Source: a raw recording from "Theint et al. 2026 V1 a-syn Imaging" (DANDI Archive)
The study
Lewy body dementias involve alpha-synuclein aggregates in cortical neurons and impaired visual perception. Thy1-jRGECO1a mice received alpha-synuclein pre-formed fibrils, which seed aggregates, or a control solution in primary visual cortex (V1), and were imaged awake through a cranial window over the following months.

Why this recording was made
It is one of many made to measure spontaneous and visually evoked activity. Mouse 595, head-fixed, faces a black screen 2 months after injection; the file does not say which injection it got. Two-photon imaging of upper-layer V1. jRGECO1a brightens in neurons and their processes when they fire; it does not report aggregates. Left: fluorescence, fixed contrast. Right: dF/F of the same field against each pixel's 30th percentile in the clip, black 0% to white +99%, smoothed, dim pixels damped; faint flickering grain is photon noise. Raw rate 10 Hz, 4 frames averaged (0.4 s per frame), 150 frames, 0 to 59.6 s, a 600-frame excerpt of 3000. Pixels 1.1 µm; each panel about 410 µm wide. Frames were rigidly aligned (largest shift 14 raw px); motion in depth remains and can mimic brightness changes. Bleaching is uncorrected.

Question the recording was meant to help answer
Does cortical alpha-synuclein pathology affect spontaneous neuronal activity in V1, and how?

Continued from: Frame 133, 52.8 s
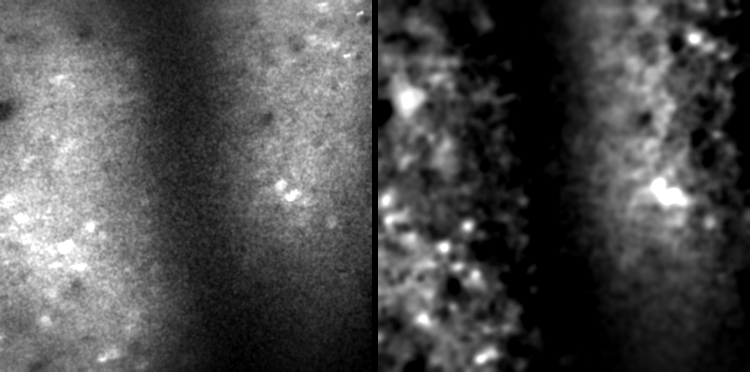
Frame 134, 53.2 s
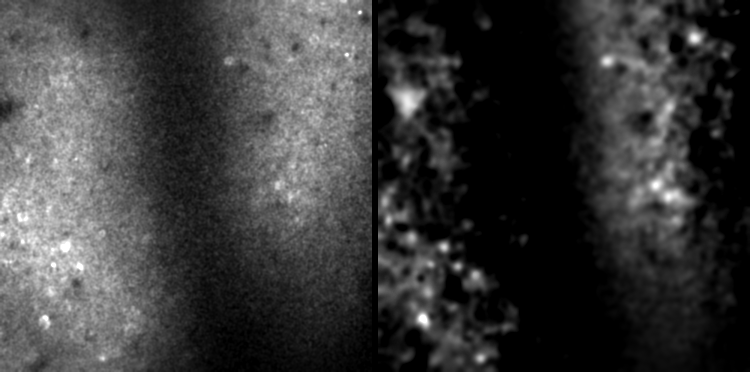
V1's shared activation drops sharply while the cortex stays displaced. The large upper-left vessel hole has barely moved since 52.8 s, so the offset is being held rather than reversed, and tissue can be compared directly between the two frames. Neuropil falls from 22–45% to 9–18% above baseline on both sides, most likely because common input ends.

The two adjacent right-hand neurons fall to about half of their earlier signal within 0.4 s. That is a typical rate for strongly active cells here, and in other Thy1-jRGECO1a mice the signal halves even faster, in about 0.11–0.18 s [PMC6181368], so their fade fits the end of a burst. Small right-hand vessel holes and lower-left somata sharpen at the same time, so a change in focus may add to the drop.

Some neurons behave differently: the lower-left cell above the small vessel hole stays bright, its upper neighbour nearly vanishes, and a ring-shaped cell further down brightens. Selective firing could explain this, but so could refocusing.

The shadow has moved only about 2 µm further, so left neuropil beside the black band looks darker mainly because its own signal has fallen.

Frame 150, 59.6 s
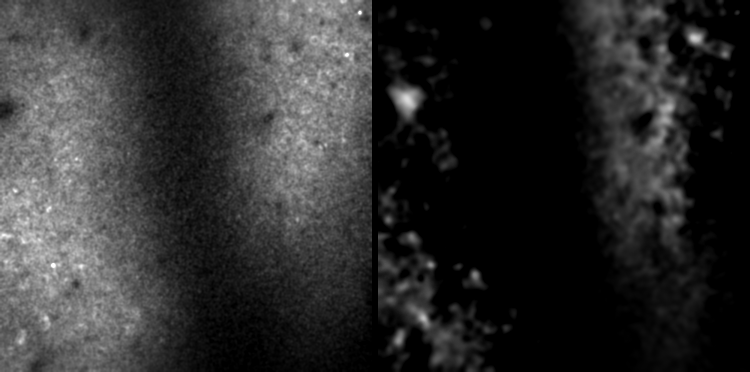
V1's activation has ended by 53.6 s, with neuropil back near baseline, and scattered firing then winds down while the cortex stays displaced. The offset stays constant to about a micrometre for over 6 s. The mouse may be holding a new posture, but tissue is rarely so still, and frame alignment may be fixing the picture in that position.

Against this sharper background, most neurons active at 53.2 s fade by 54.4 s. Neuropil rises again on both sides, by about 12–18% at 54.8 s. A far-left neuron brightens at 54.8 s and the lower cell of the right-hand pair at 55.2 s. The left cell stays active, dimming to a ring, until 57.6 s and fades by 58.0–58.4 s. That is far longer than calcium clearance alone would take, so it probably kept spiking for about 3 s; the right cell has mostly faded by 55.6 s. Such selective events in steady tissue are most likely real bursts, so at least one of that pair is a genuinely active neuron.

A lower-left ring cell appears at 57.6 s, then few somata stand out as neuropil sinks to baseline at 58.4 s and again at 59.6 s after a small rise, probably because shared input weakens. The right-hand strip, black band and upper-left patch remain displacement. This sparse firing alone cannot reveal an effect of pathology.

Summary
Upper-layer V1 shows sparse spontaneous firing: small, changing groups of neurons brighten as spikes admit calcium and jRGECO1a binds it, then fade as calcium is cleared. Neuropil, the mesh of dendrites and axons, reports more pooled activity, probably including shared recurrent and thalamic input. Brief neuropil rises of about 10–20% spanned both sides of the vessel shadow at 3.2, 6.4, 10.8 and 32.0 s, and single neurons burst strongly at 8.8, 34.0 and 35.6 s. Near-silent lulls came at 8.0, 13.2, 22.8 and 29.2 s, the deepest at 36.0 s, and at 40.0 s one cell stood out. Between them activity changed hands and sides, with right-hand bursts at 19.2 s. Vessel holes stayed in place and sharp until about 44.4 s, so these rises and lulls are probably mostly neuronal. From 44.8 s the tissue blurred, probably as the mouse moved, and it was displaced by about 25 µm at 46.4 s, at 49.6–50.0 s and from 52.8 s to the end. Neuropil followed with the tissue then reached its highest levels, mostly 10–35% above baseline from 47.2 to 52.8 s, with left-hand neurons most active, and was back near baseline by 53.6 s. Few somata were active by 59.6 s.

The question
This movie does not answer it. It shows one mouse in one 60 s excerpt, its injection is unknown, jRGECO1a does not report aggregates, and there is no control or earlier session for comparison. The frames do show that V1 at this site is spontaneously active 2 months after injection: selective firing at 8.8, 19.2 and 55.2 s, and sparse activity at 40.0 s. That activity cannot be called raised, lowered or normal. In other work, mice given striatal fibrils had raised, more synchronous layer 2/3 activity in somatosensory cortex nine months later [PMC8643497], but that is another area and time. Movement also limits measurement: at 49.6 and 59.6 s the right-hand strip and black band are mainly displacement. An answer needs motion-corrected event rates and correlations from many cells, compared between fibril- and control-injected mice over months.

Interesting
1. Somata and neuropil can separate: one neuron fired in near-silent neuropil at 40.0 s, while neuropil rose with little somatic firing at 20.8–21.6 and 41.6 s. This could mean subthreshold or distant input. Moderate confidence, because focus was steady but neuropil also contains out-of-focus cells. Test with a soma-targeted sensor plus an axonal sensor. Because alpha-synuclein is largely presynaptic, the soma-to-neuropil relation might reveal altered transmission.

2. Bouts favoured one side: right at 19.2 s, left at 35.2 s and from 45.2 s. Local subnetworks or patchy input could explain this. Moderate confidence for the first two, low for the last, when the tissue was moving. Test with volumetric imaging and distance-dependent correlations.

3. The largest and longest neuropil rise (47.2–52.8 s) coincided with tissue movement. Arousal might drive it, although layer 2/3 excitatory neurons were largely unresponsive to running in darkness in other work [PMC5030095]; a change of imaging depth could also brighten the field. Low to moderate confidence. Test with running and pupil recordings, and an activity-independent second fluorophore to correct for motion.

